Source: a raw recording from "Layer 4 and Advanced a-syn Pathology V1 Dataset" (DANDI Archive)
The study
Alpha-synuclein preformed fibrils, which seed Lewy-like aggregates, were injected into mouse primary visual cortex (V1), and neuronal calcium was imaged there in vivo months later. The collection covers layer 4 (Scnn1a-Cre:GCaMP8s mice, 3-6 months after injection) and advanced pathology (Thy1-jRGECO1a mice, 11-13 months).

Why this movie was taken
It is one of many recordings, not chosen for what it shows. It is a spontaneous activity run, with no visual stimulation run indicated, in a live Scnn1a-Cre:GCaMP8s mouse 4 months after injection; whether it got fibrils or was a control is not stated. GCaMP8s, mainly in layer 4 excitatory neurons, brightens when they fire and does not label aggregates. Left: two-photon fluorescence, fixed contrast. Right: the same field as dF/F over each pixel's 30th percentile in the clip, black 0% to white +120%; speckle is noise, embossed edges are motion. Imaging was 10 Hz; four raw frames are averaged per frame (about 0.4 s), so faster events are blurred. The clip is 59.6 s (raw frames 607-1206 of 3000), rigidly aligned and smoothed. Scale is not recorded; the view may be rotated or mirrored.

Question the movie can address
Which cells, if any, change brightness during this minute, when, and how are any changes distributed in time and across the field?

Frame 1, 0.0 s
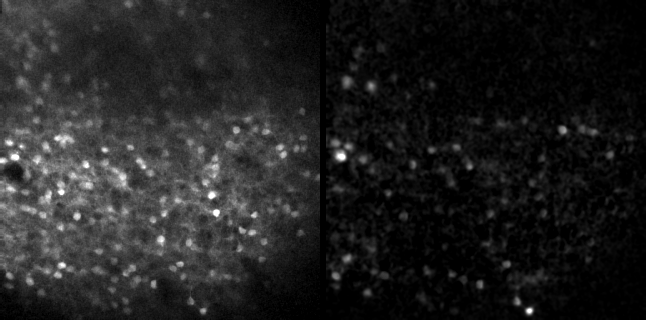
These are mainly layer 4 excitatory neurons of mouse primary visual cortex, expressing GCaMP8s. Layer 4 receives much of the thalamic visual input, amplifies it through recurrent excitation held in check by local inhibitory cells, and passes it to the upper layers. When a neuron spikes, calcium enters through voltage-gated channels and the sensor brightens, then fades as calcium is cleared, so at this frame rate each flash probably sums a short burst.

Labelled somata crowd one broad band set in a hazy neuropil of dendrites and axons, and thin out on either side, probably because the imaging plane cuts obliquely through layer 4 or expression is uneven. A round dark gap among the cells is probably a blood vessel.

With no visual stimulation run indicated, the recording probes ongoing activity set by thalamic drive, recurrent input and arousal. The sensor cannot show alpha-synuclein aggregates, and the mouse's treatment is unknown.

At this moment activity is sparse: a scattered minority of somata sit above their own baselines, strongest in one cell beside the probable vessel and another at the band's far margin, while most neurons and the neuropil stay near baseline. Many resting-bright cells are dark in dF/F, so their brightness probably reflects sensor level or steady calcium, not a new event.

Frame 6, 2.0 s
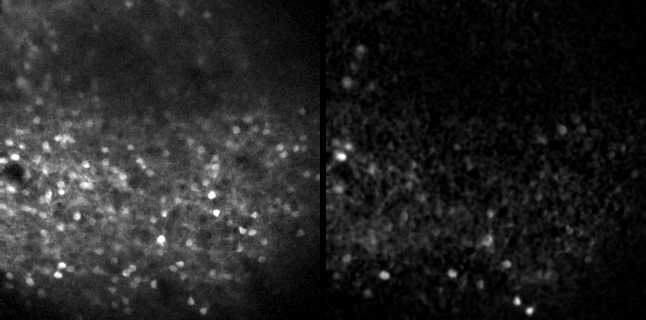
Layer 4 neurons are firing mostly one by one, with different cells taking turns against a quiet background. A soma near the band's far margin rises within about 0.4 s around 1.2 s, peaks near 1.6 s and is already fading, as expected when a short burst lets calcium in quickly and clearance takes longer. A neighbour along the same margin glowed weakly at 0.4 s, sank, and is up again now, while a group on the band's opposite edge has dimmed toward baseline.

The cluster beside the probable vessel and a pair beyond the far margin stay elevated throughout. GCaMP8s usually decays within about a second, so these cells are probably still firing repeatedly.

In the latest frame a faint haze rises across the neuropil on the vessel side of the band, without matching flashes in most somata there. It may be shared synaptic or axonal activity beginning, but one frame cannot exclude a small focus shift.

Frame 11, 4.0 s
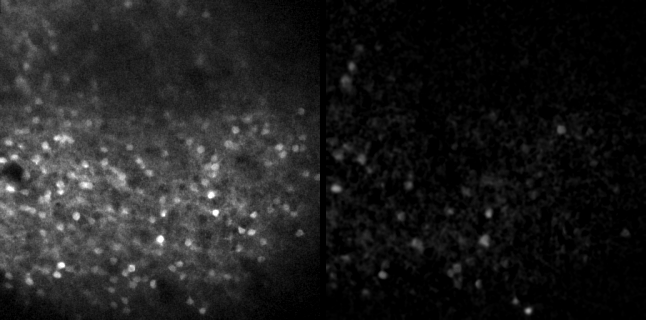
Layer 4 settles into sparser activity that keeps changing hands, with no burst recruiting the band as a whole: the number of raised somata roughly halves between 0 and 4.0 s. Next to the probable vessel, the brightest neuron sinks over about 2 s to a weak signal, while a cell on the vessel's other side brightens at 3.2 s and stays up. The first cell has probably stopped its repeated firing, leaving clearance to remove the calcium.

Two neighbouring mid-band neurons brighten by 2.4 s and are still raised at 4.0 s, longer than one short burst would usually last, so they are probably still spiking. Shared input could explain their timing, but one coincidence cannot show it. Another neuron jumps at 3.6 s and is already fading by 4.0 s, the pattern of a single brief burst. Far-margin cells dim, though one of the pair beyond it remains active.

The neuropil haze clears within one frame, by 2.4 s, and returns at 3.2 s for another single frame, nearly as strong as before. The sparse tissue beyond the band lifts more this time, so part of the second rise may be optical. Neither grew into a population event.

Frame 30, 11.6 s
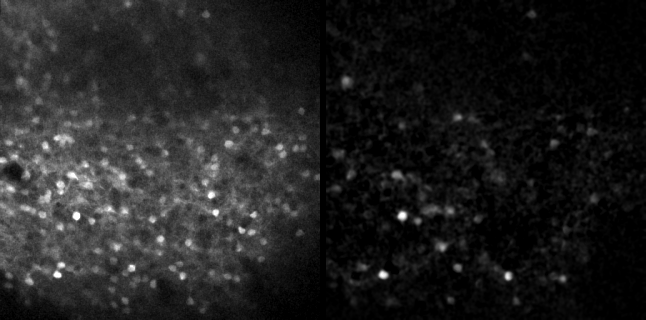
Layer 4 shifts from weak, scattered firing to strong, sustained activity in a few neurons that switch on almost together. The two mid-band cells raised at 4.0 s fade, as does the neuron beside the probable vessel. At 6.0–6.8 s a brief neuropil haze accompanies short flashes in several other neurons, though smeared somata suggest tissue movement.

Between 7.2 and 7.6 s, two adjacent mid-band neurons jump from weak signals to near their maximum within one frame, alongside another brief neuropil rise. A far-margin neuron that had flashed early and then sunk to baseline starts rising in the same frame and is strong by 8.0 s. Shared thalamic or recurrent input is a good candidate for so tight a start, though it was seen only once and movement persists. With GCaMP8s's fast decay, signals this long probably mean repeated spiking.

The adjacent pair then diverge: one sinks to less than half its peak by 11.6 s, while its partner dips and recovers almost fully, so they are recruited together but do not stay locked. Another far-margin neuron climbs stepwise from about 8.8 s and is strong by 11.6 s, and one beyond the band, dark at 8.0 s, is active again.

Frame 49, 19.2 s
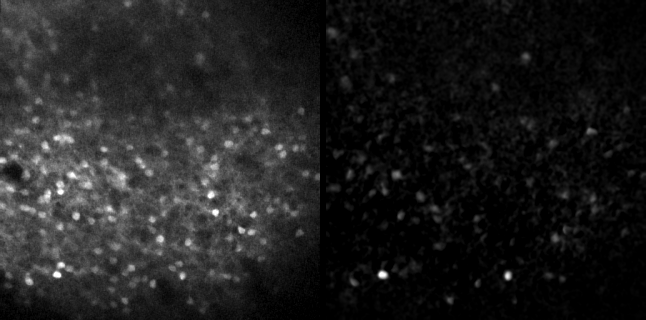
Layer 4 activity is dominated by two far-margin neurons that stay strongly raised through most of this stretch, while weaker cells still take turns. One has been bright for over 10 s, far outlasting GCaMP8s decay, so it is probably spiking almost continuously; impaired calcium clearance is a less likely alternative that this movie cannot exclude. The second weakens somewhat after about 17 s.

The mid-band survivor of the adjacent pair drops by half between 11.6 and 14.0 s, then declines slowly over several more seconds, so its firing probably tapers. Another neuron toward the vessel peaks at about 14.4 s and then declines. On the side away from the vessel, a cell lights up from 13.6 s with fine processes around it, probably its dendrites, peaks at 15.6 s and has largely faded by 19.2 s. At 15.6 s a vessel-side soma flashes and is weak again one frame later, as after one brief burst. Two touching mid-band somata overlap at 16.8 s, but one had started earlier and fades first.

Diffuse signal is low at 12.8 s and rises at 15.2–15.6 and 18.0 s, but the sparse tissue beyond the band lifts at least as much each time. These rises are therefore poor evidence of input to layer 4 and probably reflect light, focus or blood volume.

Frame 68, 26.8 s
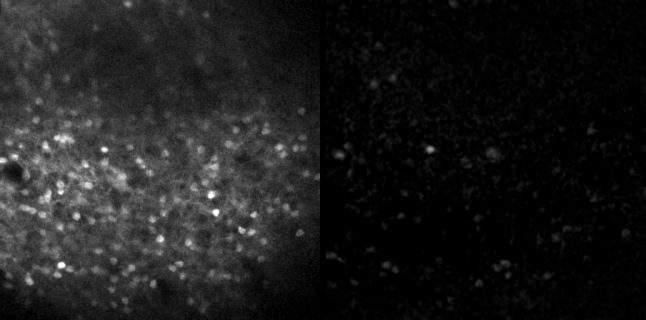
The long-active far-margin neurons now drop together, then part. Between 19.2 and 20.4 s the brighter one falls to less than half its plateau, and it is nearly at baseline by 24.4 s, so the cell can clear calcium promptly once firing slackens; this weakens the impaired-clearance explanation. Its counterpart also falls by nearly half between 19.2 and 20.0 s, but then climbs back to a second peak near 22.8 s before fading. A shared loss of drive could explain the joint fall; the rebound shows that one of them resumed firing alone.

As they drop, a nearby cell flashes at 20.0–20.4 s with processes radiating from its soma, during a brief neuropil rise on the vessel side that the sparse tissue does not share. Its processes fade by 20.8–21.2 s, before the soma, as expected if a burst raised calcium in thin dendrites that clear it quickly.

Activity also passes among cells touching the first neuron: one peaks near 24.0 s, another near 25.2 s, and both have largely faded by 26.8 s. Shared local input could link them, but chance turn-taking would look similar. Across the band, a weakly active neuron surges at 25.6 s and is then declining. A diffuse rise at 22.0–24.0 s is stronger in the sparse tissue than in the band, so it is not good evidence of layer 4 input.

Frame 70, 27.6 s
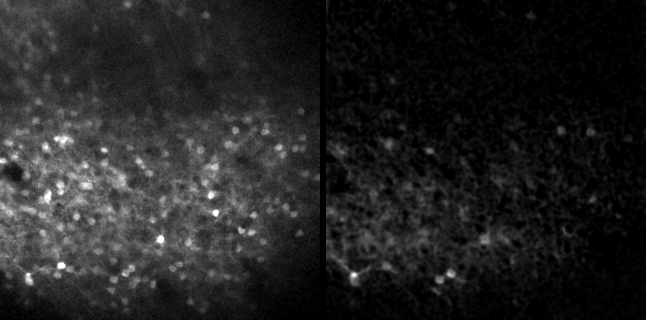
Layer 4 shows its most extensive neuropil signal so far, together with a few firing neurons. Between 27.2 and 27.6 s, calcium signal rises through the mesh of labelled dendrites and axons across most of the band, strongest on the vessel side at about 15% above its resting level, while the sparse tissue beyond scarcely changes and many somata stay as dark gaps. This probably reflects a shared volley of thalamic or recurrent input that brings only some cells to spiking. Tissue motion appears at 27.2 s, so a focus shift may contribute, and an arousal change could underlie both.

In the same step, the edge neuron that flashed with radiating processes at 20.4 s fires again, and the same two branches light up. Their unchanged layout supports their being that cell's own dendrites, filled with calcium by back-propagating spikes or local dendritic spikes. Two neighbouring edge neurons and one deeper in the band brighten with it, consistent with common drive, though one coincidence cannot prove it. Meanwhile, the brightest cell at 26.8 s fades, so even now firing is not band-wide.

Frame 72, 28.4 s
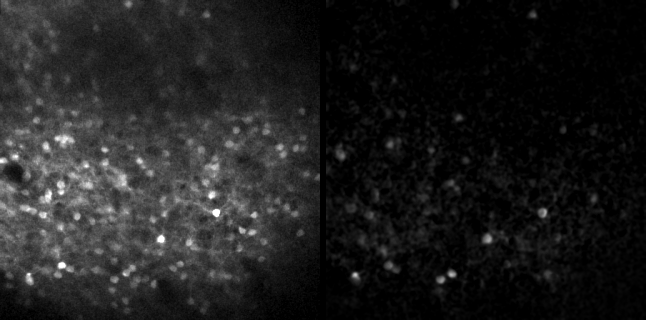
The shared neuropil signal first evens out, then collapses, while a small set of somata outlasts it. At 28.0 s it weakens slightly on the vessel side but holds in mid-band and reaches farther along the band, and by 28.4 s it is mostly gone. The probable input volley was therefore brief, under about a second, and did not tip layer 4 into self-sustaining, band-wide firing. Local inhibition probably helped contain it, though a return to focus could also remove some haze.

In the edge neuron, the branches dim at 28.0 s and have almost vanished by 28.4 s, while its soma keeps more than half its peak signal. Thin dendrites have more membrane per volume and usually clear calcium faster than cell bodies. The two neighbouring edge neurons and the deeper cell stay raised, so they are probably still spiking or only beginning to clear calcium.

A cell beside the vessel strengthens by 28.4 s, and a mid-band neuron that is always resting-bright starts at 28.0 s and peaks at 28.4 s, as the haze fades. These staggered starts suggest individual recruitment rather than one synchronous discharge.

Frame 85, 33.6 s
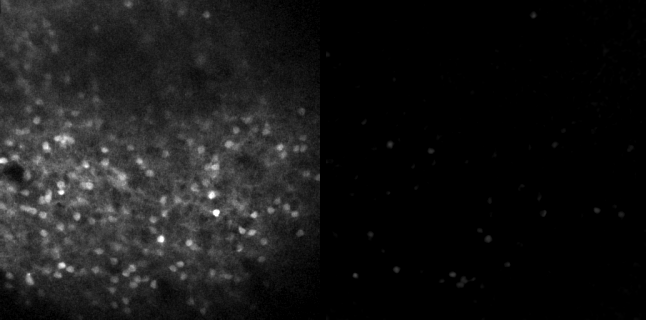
Layer 4 returns to individual firing after the volley, with brief bursts passing between cells. Most edge neurons that outlasted the neuropil signal weaken by 29.2–30.0 s, as expected when spiking slackens and calcium is cleared.

Two adjacent mid-band neurons then alternate: one is bright at 28.8–29.2 s, its neighbour flashes at 29.6–30.0 s as the first dims, the first leads again at 31.2–32.0 s, and the neighbour peaks at 32.8 s. Shared input with different spike timing, or mutual inhibition through interneurons, could produce this, but so could chance. An edge neuron surges from 31.6 s, peaks at 32.4 s and is fading by 32.8 s, probably after one short burst. Two cells on the side away from the vessel and a small edge cluster strengthen by 32.8 s, during some tissue motion.

At 33.2–33.6 s diffuse signal drops across the field, by about 15% in the band and 10% in the sparse tissue. Steady bright somata keep nearly all their contrast over their surroundings, so a simple loss of light explains only part of it. A fall in shared neuropil activity is a good candidate for the rest, with blood-volume change or defocus possible; recently active somata fade at their own pace.

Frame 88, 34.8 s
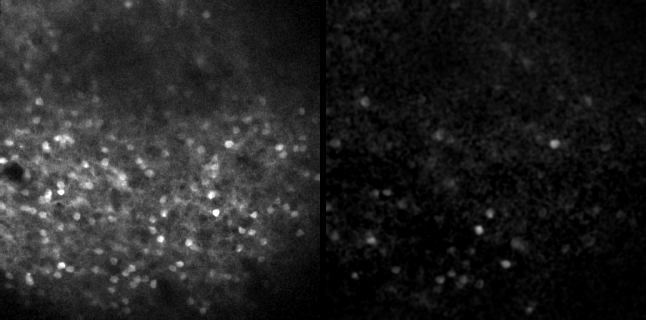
Layer 4 is still firing sparsely as the field-wide dip ends, and the active cells have changed again. Diffuse signal is still low in the band at 34.0 s and returns by 34.4 s, with the sparse tissue recovering first and rising well above its resting level by 34.8 s. That spatial difference, in a stable image, points away from tissue movement and suggests at least two contributions: a return of neuropil activity in the band and a separate light, haze or blood-volume change.

Because that recovery lifts every cell, differences between neighbours are the better evidence of firing. One mid-band neuron climbs clearly at 34.4 s and further at 34.8 s, while the soma touching it stays weak, and another neighbour appears only at 34.8 s. These staggered changes probably reflect separate bursts. Near the band's margin away from the vessel, a neuron jumps by 34.4 s and stays bright, probably through continued spiking. An edge neuron strengthens at 34.8 s, while the small cluster near it remains weakly active throughout.

Faint neuropil signal is patchy by 34.8 s, too weak to indicate another volley.

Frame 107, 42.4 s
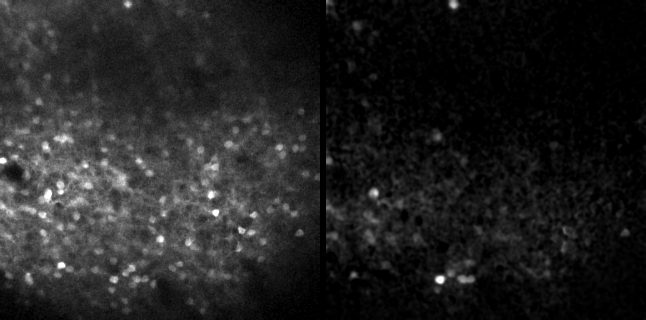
Layer 4 moves from scattered firing, through a stretch that is hard to read, into another neuropil rise with strong local firing. Near the band's margin away from the vessel, the neuron active at 34.8 s dims at 36.0 s and brightens again at 37.2 s, probably through separate bursts. Two touching vessel-side neurons are raised together at 36.0–37.2 s, then fade.

At 38.4–40.0 s the neuropil falls and somata gain crescent edges, so tissue movement makes apparent silencing there unreliable. A cell beside the vessel is still strong at 40.0–41.2 s and drops by 42.4 s.

Calcium signal steps up through vessel-side neuropil at 40.8 s, ebbs a little, then rises again and spreads along the band by 42.4 s, leaving some somata dark. The sparse tissue beyond stays at its resting level, favouring shared input over a field-wide light change. Within the small edge cluster, two neurons lead at 41.2 s; by 42.4 s one cell is intensely active beside an adjacent pair, probably through local or shared excitation. An isolated neuron far outside the band fires over the same period.

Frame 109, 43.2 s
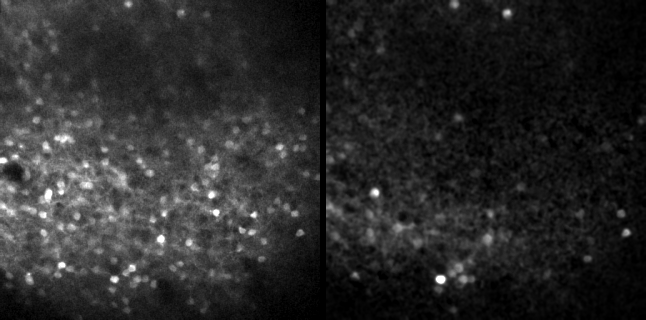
Layer 4's second neuropil rise builds to its peak while firing passes to new neurons. The signal grows along the band from 42.4 to 42.8 s and again to 43.2 s, when vessel-side and mid-band neuropil is about 15% above rest and brightest in a strip running toward the small edge cluster. The input is probably strongest there. By 43.2 s the sparse tissue beyond the band has also lifted, by about 10%, so a light, focus or blood-volume change probably adds to the peak.

Within the edge cluster, the leading neuron stays intensely bright while the adjacent pair holds a lower level, so strong firing in one cell does not carry its neighbours with it. Two somata deeper in the band strengthen from 42.8 to 43.2 s. Nearer the vessel, another cell stays bright throughout, probably through repeated spiking.

Outside the band, a neuron jumps from baseline only at 43.2 s, as the isolated neuron near it weakens. Two cells at the end of the band away from the vessel also brighten then. These staggered starts again suggest selective recruitment rather than one synchronous discharge.

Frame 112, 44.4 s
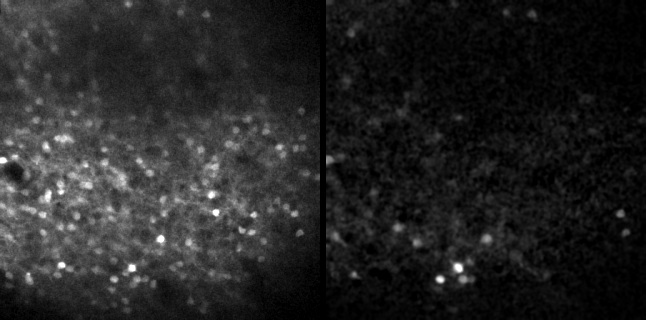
Layer 4's second neuropil rise declines only gradually, while individual somata start and stop separately beneath it. The bright vessel-side strip softens from 43.6 s, but at 44.4 s neuropil is still about 10% above rest along the vessel-side and middle band, as the sparse tissue falls back. This rise therefore outlasts the one at 27.6 s and still has not ignited the band.

Within the edge cluster, activity passes between neighbours. One neuron, moderately active at 43.2–43.6 s, surges at 44.0 s, while the former leader starts to fade and is the dimmer of the two by 44.4 s. The adjacent pair stays modestly raised. Local excitation could hand firing on in this way, but shared input with different spike timing would look similar.

The vessel-side cell I took to be firing repeatedly falls smoothly to about a quarter of its peak by 44.4 s, probably calcium clearance after its spikes stopped. A deeper neuron peaks at 43.6 s and then fades, as after a short burst. Outside the band, the neuron that jumped at 43.2 s dims by 44.0 s as another near it appears, and a cell beside the vessel brightens at 44.4 s.

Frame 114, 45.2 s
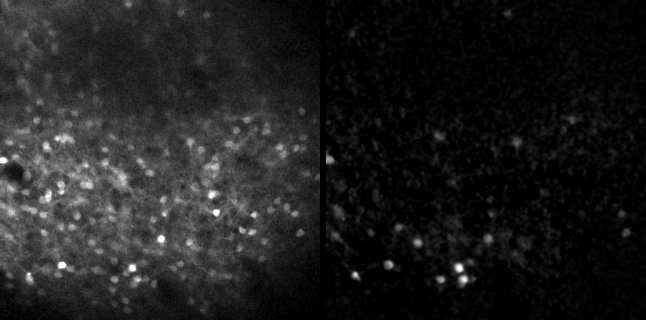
Layer 4's second neuropil rise ends abruptly while local firing continues. Neuropil is still about 10% above rest at 44.8 s and back near rest by 45.2 s, so the raised state has lasted some 2.5 s in all. Edge distortion suggests movement contributed to the last step.

In the edge cluster, one of the modestly raised adjacent pair surges at 44.8 s and stays bright at 45.2 s, while the former leader dims further. The neuron that took over at 44.0 s remains bright, so firing overlaps between neighbours and is not a strict handoff.

Farther along that edge, on the vessel side, the same neuron that lit its branches at 20.4 and 27.6 s brightens again at 44.8 s, with its processes visible. They fade by 45.2 s while the soma stays raised, repeating the faster dendritic clearance seen at 28.4 s in this cell. A nearby soma appears at 44.8 s and strengthens, but one process reaching its way does not show they are connected. Across the band, another neuron with a short process becomes clear by 45.2 s.

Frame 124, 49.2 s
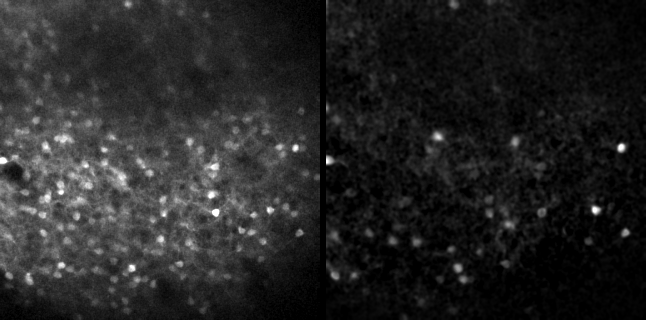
Layer 4's firing moves from the edge cluster to neurons at the end of the band away from the vessel. At 46.0–46.4 s diffuse signal falls across the field, by about 17% in the band's neuropil and 12% in the sparse tissue. Steady somata lose only about half as much contrast, and the image stays in register, so light loss alone does not account for it; quieter neuropil is a good candidate for the rest. The edge-cluster cells and the vessel-side neuron with dendrites decay smoothly straight through the dip and are still weaker when it ends, so their own firing had slackened.

At 48.0 s a mid-band neuron flashes and is fading by 48.4 s, probably a single short burst, while a neuron across the band climbs through 49.2 s. Three vessel-side somata stay modestly raised. At the far end, one neuron surges at 48.4–48.8 s, and a second jumps from near baseline at 48.8 s; both are intense at 49.2 s, while a third beside them rises more modestly. Shared drive is possible, though the starts are staggered by about 0.4 s.

Diffuse signal at 49.2 s lifts more beyond the band than within it, making it poor evidence for a new input volley.

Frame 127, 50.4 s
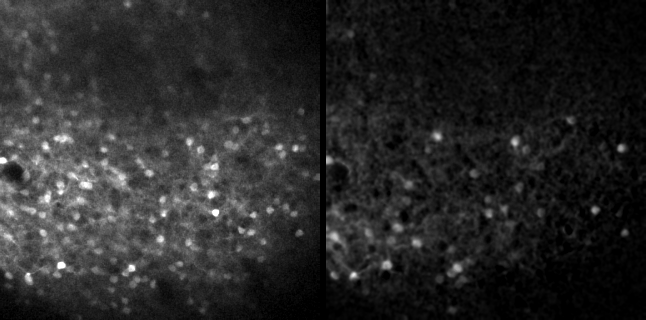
Layer 4 recruits its vessel-side neurons and neuropil in a third rise, while firing at the opposite end subsides. The two far-end neurons that were intense at 49.2 s fall to about half by 50.4 s, at similar rates, as expected when spiking slackens and calcium is cleared.

One vessel-side neuron leads: its soma and a tapering process, probably a proximal dendrite, brighten from 49.6 s and stay bright. Only at 50.4 s do two edge neurons surge together from near baseline, with long thin processes around them, and two deeper somata brighten. One of the pair is the neuron whose branches lit at 27.6 and 44.8 s, and the same branches appear again, so spikes have probably carried calcium into its dendrites.

In that same step, neuropil on the vessel side jumps by more than 10%, while the sparse tissue beyond the band, slightly raised since 48.8 s, is dimming, and some somata stay dark. That favours shared input over a general light change, though a focus shift could sharpen the processes. The lead cell's head start suggests staggered recruitment, but does not show that it drove the others.

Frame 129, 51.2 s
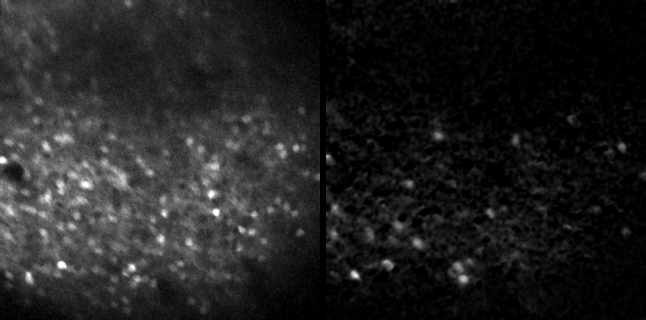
Layer 4's third rise recedes from the neuropil, while vessel-side edge neurons keep firing and one more joins them. Diffuse calcium signal thins at 50.8 s and is about half its peak by 51.2 s, so this probable input also failed to ignite the band. Somata smear at 51.2 s, however, so tissue movement may exaggerate the final drop.

The branching edge neuron strengthens at 50.8 s, with two processes diverging from its soma, while its partner merely holds its level and then weakens at 51.2 s. They were probably recruited together but then fired differently. By 51.2 s the processes are thinner and the soma stays bright, which fits faster dendritic clearance, though motion blur would also hide thin branches.

A deeper neuron peaks at 50.8 s and then weakens. In the small edge cluster, a weakly raised soma strengthens at 50.8 s and becomes the cluster's brightest by 51.2 s. Because it rises while its surroundings dim, a new burst is the likeliest explanation.

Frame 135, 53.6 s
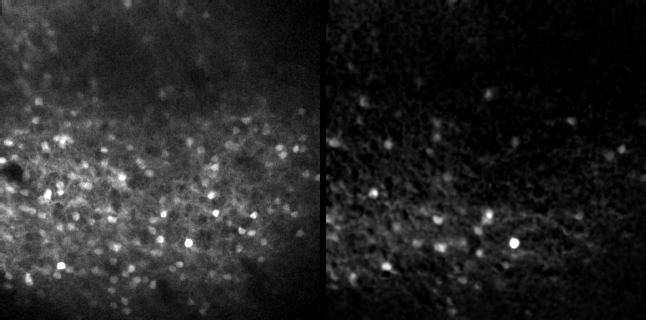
Layer 4 enters a fourth neuropil rise after the third, with one edge neuron firing again and a new neuron starting sustained activity. The branching edge neuron dims at 51.6 s, then surges at 52.0 s with both processes relit. They thin by 52.8 s, before the soma falls at 53.2 s, so calcium probably re-entered the dendrites with a second burst. One process reaches toward its raised partner, but that overlap does not show a connection.

As the small edge cluster fades, a neuron between it and mid-band rises from baseline at 51.6 s, becomes intense by 52.0 s and stays so, probably through repeated spiking. A mid-band cell nearby surges at 53.2–53.6 s. Near the vessel, one soma flashes at 52.0 s, and its neighbour becomes bright only at 53.6 s.

Vessel-side neuropil rises at 52.0 s, sinks, and climbs again from 53.2 s to about 15% above rest at 53.6 s. The sparse tissue beyond is below its resting level at first and only returns to it, so a field-wide light change does not explain the rise. The tissue is also less steady than at any earlier time, so movement, a focus shift or a change in arousal may accompany it.

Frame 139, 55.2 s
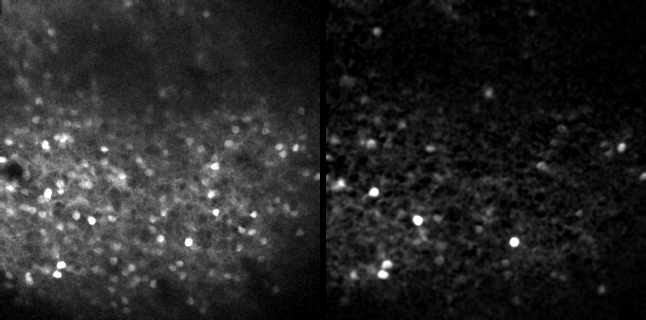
Layer 4 reaches its strongest and longest neuropil rise, with nearly as many somata active as at the start of the movie. Neuropil is 16–18% above rest on the vessel side and 11–14% in mid-band from 54.0 to 55.2 s, with little change in the sparse tissue. At first it is strongest in a strip running along the band, whose border keeps its position from frame to frame and so probably follows the tissue; by 55.2 s it is more even. Shared input lasting seconds, perhaps with a change in arousal, would fit. Unsteady tissue means a focus shift may add to it.

Even so, firing stays selective. The neuron intense since 52.0 s stays bright throughout, well beyond GCaMP8s decay, so it is probably still spiking repeatedly. A mid-band cell surges at 54.0 s and has largely faded by 55.2 s, as after a short burst, and its active neighbours fade with it.

Near the vessel, the soma raised at 53.6 s strengthens and holds, and another lights up from 54.4 s. A deeper neuron begins at 54.8 s and is intense by 55.2 s, with a trailing process that is probably a calcium-filled dendrite. At the edge, the neuron that fired for over 10 s early in the movie surges again at 55.2 s, touching one already active; shared or local excitation is possible, but chance would look similar.

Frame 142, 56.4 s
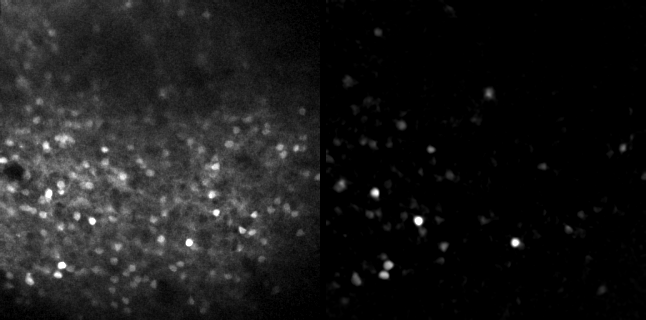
Layer 4's long neuropil rise ends while the same few neurons keep firing. Neuropil stays high at 55.6 s, begins to fall at 56.0 s, and drops below its resting level at 56.4 s, when the sparse tissue falls too. The sharper fall in the band suggests the shared activity stopped, but the field-wide part, like the dips at 33.6 and 46.4 s, may include a light, focus or blood-volume change.

The neuron intense since 52.0 s, the deeper one that surged at 55.2 s and the vessel-side soma beside it all stay bright through the drop, so they are probably still spiking repeatedly and their firing does not depend on the neuropil rise. The touching edge pair also remains raised through 56.0 s and dims at 56.4 s, partly because its surroundings dim.

The deeper neuron's trailing process stands out at 55.6 s and then thins while the soma stays bright. By 56.0–56.4 s a rounded spot remains next to the soma, so part of what I called a dendrite may be a small neighbouring cell. Between this neuron and the edge, another soma emerges at 55.6 s and persists, while a vessel-side cell fades over the same step. A second edge cell beside the pair strengthens by 56.0 s.

